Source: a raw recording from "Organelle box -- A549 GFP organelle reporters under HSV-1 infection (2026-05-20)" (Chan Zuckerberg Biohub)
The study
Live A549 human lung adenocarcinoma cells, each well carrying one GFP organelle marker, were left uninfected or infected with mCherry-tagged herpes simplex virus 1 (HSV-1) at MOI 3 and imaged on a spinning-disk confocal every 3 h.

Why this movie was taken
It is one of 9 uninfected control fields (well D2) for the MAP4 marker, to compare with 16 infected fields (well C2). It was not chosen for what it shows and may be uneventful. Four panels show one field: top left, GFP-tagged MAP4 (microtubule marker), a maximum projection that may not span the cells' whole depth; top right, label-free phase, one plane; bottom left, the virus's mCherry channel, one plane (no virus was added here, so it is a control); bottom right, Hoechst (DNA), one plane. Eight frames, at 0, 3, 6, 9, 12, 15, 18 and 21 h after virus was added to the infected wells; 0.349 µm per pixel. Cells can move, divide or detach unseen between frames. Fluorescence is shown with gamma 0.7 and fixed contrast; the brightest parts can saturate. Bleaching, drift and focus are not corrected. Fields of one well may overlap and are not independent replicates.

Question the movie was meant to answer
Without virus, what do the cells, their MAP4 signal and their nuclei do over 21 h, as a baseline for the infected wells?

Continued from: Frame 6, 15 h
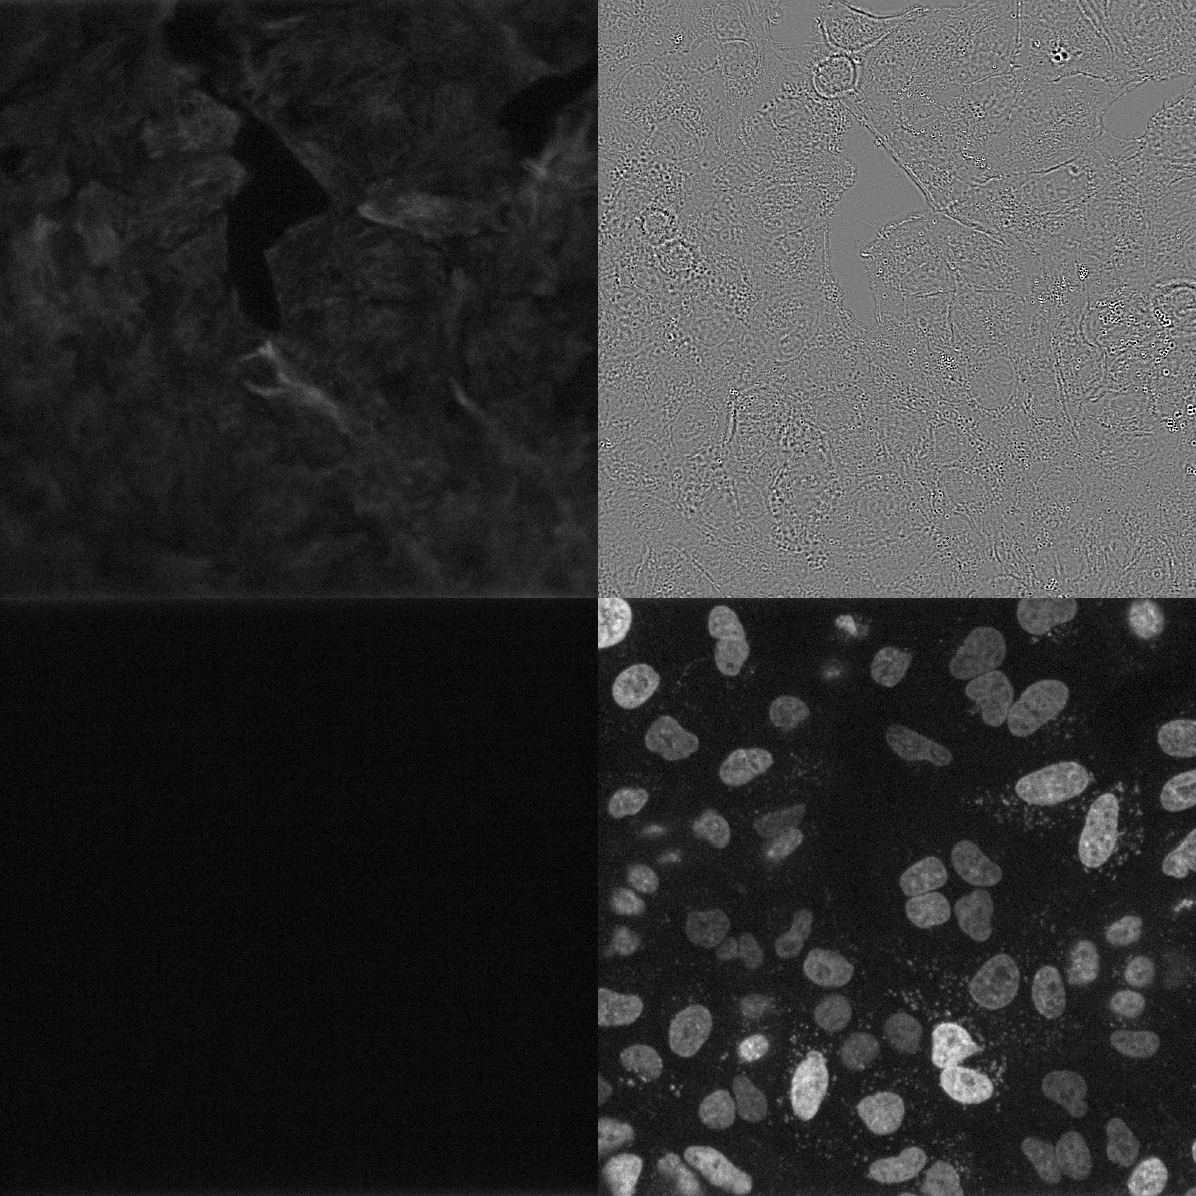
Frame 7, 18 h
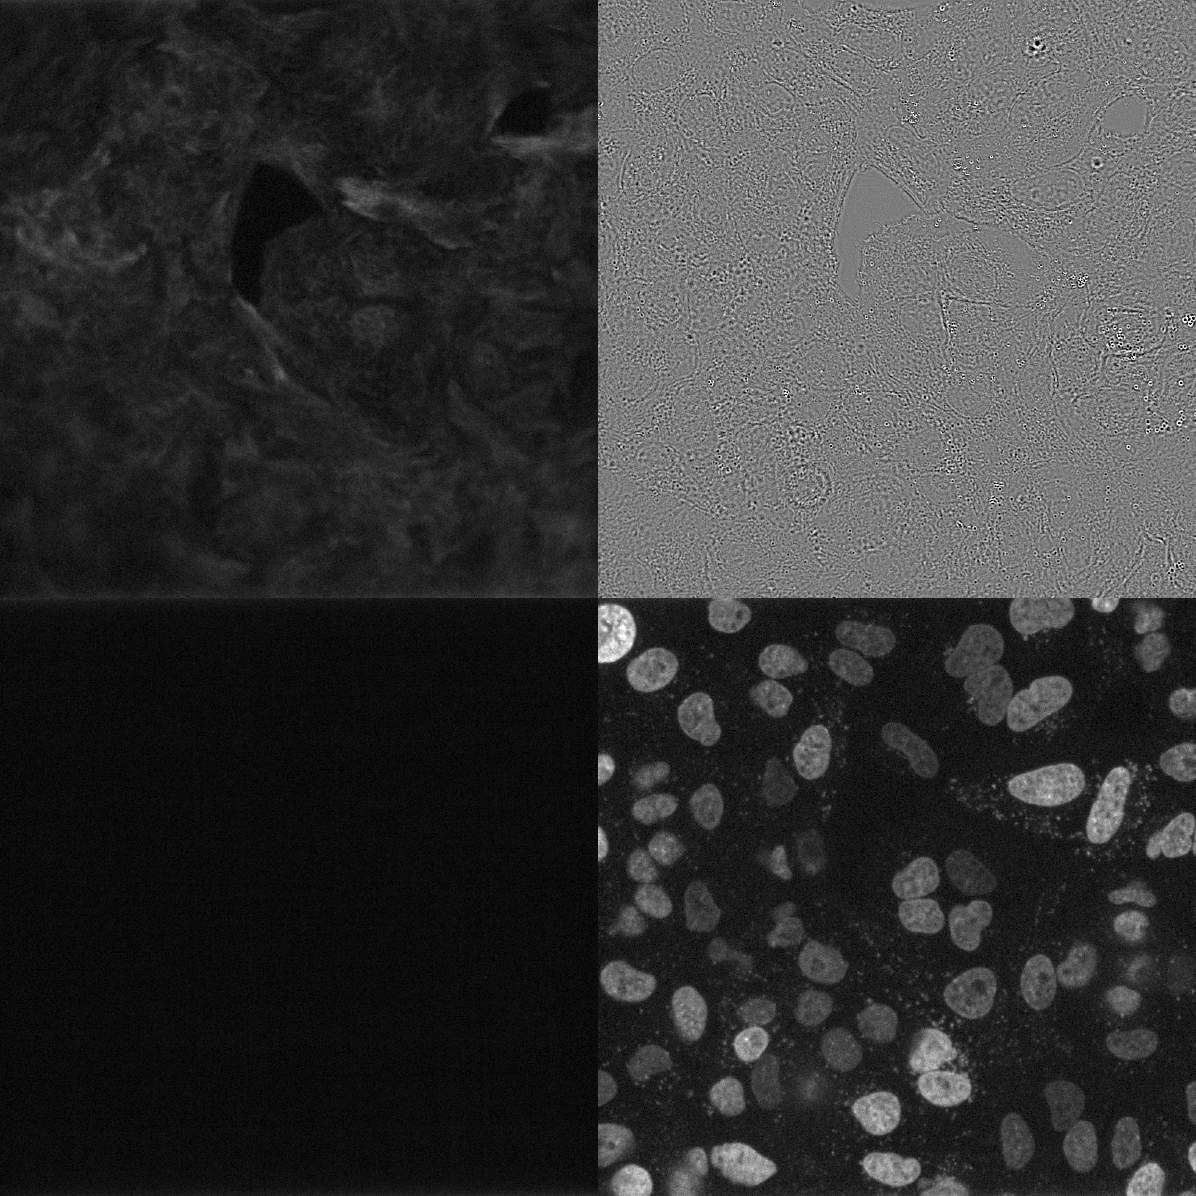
The monolayer keeps filling in as cells that were finishing division respread. The rounded pair at far left has flattened, and larger, textured nuclei have replaced its small chromatin masses. The cell rounded at the channel's upper end has also flattened. Two nuclei now sit there, probably its decondensed daughters, which strengthens the 15 h reading, although neighbours moved enough to make identity uncertain.

A new rounding appears in the lower centre: a bright elongated nucleus has become a faint blur inside a refractile round cell, whose chromatin has probably risen out of the plane as it enters mitosis. Death cannot be excluded.

The central pocket has lost nearly half its area in 3 h, and the upper-right gap is now a small round hole. Much of the pocket's rim is smooth and concave, while the central island's convex edge is slightly ruffled. In other epithelia, convex edges crawl and concave edges are pulled in by a contractile cable [PMC12527913], so both probably act here, but actin is unlabelled. MAP4 stays blurred and still cannot report microtubule state. Cytoplasmic Hoechst specks, possibly dye in vesicles or mitochondrial DNA, persist around several nuclei. With mCherry dark, they need no virus.

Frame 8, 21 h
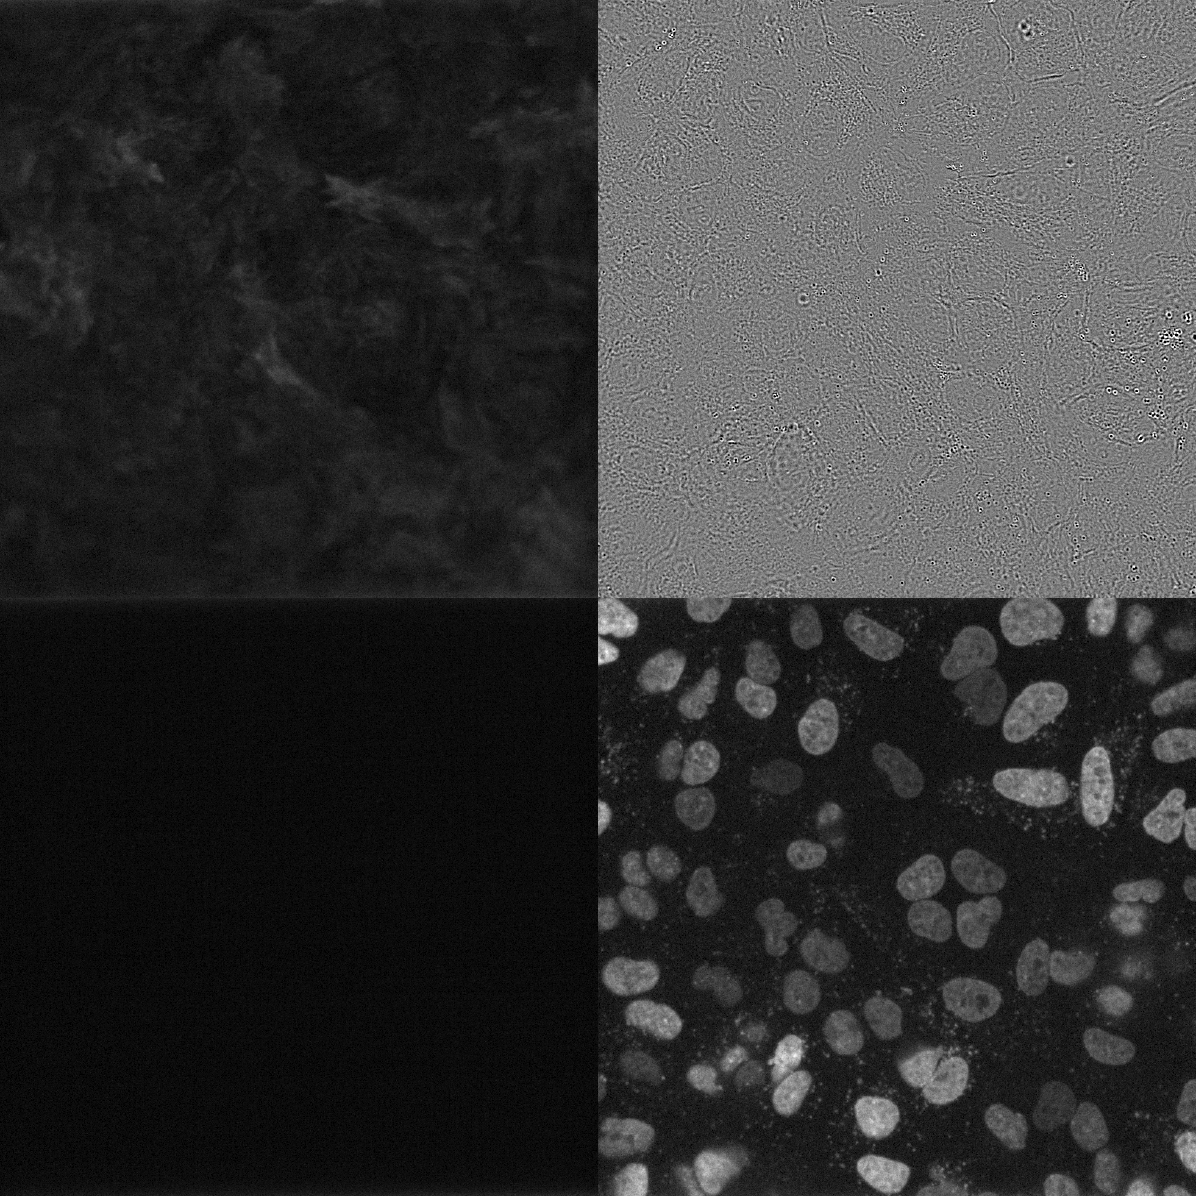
The epithelial cells have sealed the sheet: the central pocket and the small upper-right hole are both gone, with MAP4-filled, granular cytoplasm now covering them. Crawling margins probably met from several sides, though a contractile actin ring could also have helped, and 3 h sampling cannot separate the two.

Proliferation accompanied closure. At the upper left edge, a very bright, coarse-textured nucleus has given way to two smaller ones, probably daughters of an unseen division. In the lower centre, the refractile round cell has flattened and two bright, touching nuclei lie beside its place, favouring mitosis over death. Neighbouring nuclei also shifted, so that identity is uncertain.

The four clustered central nuclei remain together, consistent with sister cells dispersing little in a crowded sheet. Lobed and fragmented nuclei also persist.

MAP4 remains too blurred to show microtubule state. With mCherry dark throughout, the uninfected baseline includes division, crowding, irregular nuclei and focus-driven MAP4 dimming.

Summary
A549 cells spread by crawling, round up to divide, then flatten and decondense their chromatin. MAP4-lined microtubules extend into advancing margins and refill respreading daughters. At 0 h the cells formed islands around bare substrate, with some lobed or paired nuclei and one cell at the field edge probably in anaphase or telophase. At 3 h one cell had pushed a broad fan into the gap; by 6 h two separate cells with dense chromatin bars had replaced it, and by 9 h both had large interphase nuclei. More rounded or condensed cells at 6 and 9 h gave way to nuclear pairs by 12 h, and further likely divisions ran through 21 h. The number of nuclei in the field roughly doubled (about 48 to 92), although some cells may have moved in. Margins advanced together: bare substrate fell from about a fifth of the field at 0 h to about 7% at 12 h, the channel was pinched into a pocket by 15 h, and the sheet was sealed by 21 h. Filaments were readable from 3 to 12 h, but blurred afterwards across the whole field, most likely through lost focus. mCherry stayed dark throughout.

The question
The movie partly answers it. For cells and nuclei the baseline is clear: uninfected cells crawl, divide and close the sheet (0, 6, 12 and 21 h), while keeping uneven, lobed and paired nuclei. Rounding, condensed chromatin and abnormal nuclei therefore do not by themselves indicate infection. No death was established, though one small compact nucleus vanished between 3 and 6 h and death could be missed at 3 h intervals. For MAP4 the answer is weak: 3 to 12 h shows normal filaments, but 0 h and 15 to 21 h are too blurred. In two other uninfected fields of this well, MAP4 brightness also rose and fell with phase sharpness, so focus dominates it. One infected field was already brighter and sharper at 0 h than this field ever was, so MAP4 levels cannot be compared directly between the wells, and late MAP4 loss in infected wells cannot be judged against this field. Fields from one well give no well-to-well variation.

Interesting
1. Several large, bright nuclei were later replaced by condensed chromatin or daughter pairs (0 to 6 h, 6 to 12 h), perhaps because they held G2 DNA content. Yet a bright touching pair persisted from 6 to 21 h without evident division, and its Hoechst signal fell by about half at little-changed area, against about a fifth for nuclei overall. Brightness is therefore not a fixed readout of DNA content; dye loss or focal height could contribute, and arrest or polyploidy remains possible. Confidence is low to moderate. Calibrated DNA content with a FUCCI reporter would test it.

2. Two adjacent central nuclei became four between 6 and 12 h, and stayed clustered. A phase border between the original two, and borders among the four by 15 h, favour two separate cells, perhaps sisters with similar cycle timing; one multipolar division is less likely. Confidence is moderate. Imaging every 5 to 10 min with membrane and histone labels would decide.

3. Cytoplasmic Hoechst specks became more numerous by 15 to 21 h, roughly in step with cell number: about three to four were detected per nucleus both at 0 h and at 21 h. They also occur in other uninfected fields. They could be dye in lysosomes, mitochondrial DNA, cytosolic DNA or mycoplasma. I am confident they exist, but not of their identity. LysoTracker, TFAM and anti-DNA staining, plus mycoplasma PCR, would separate these.

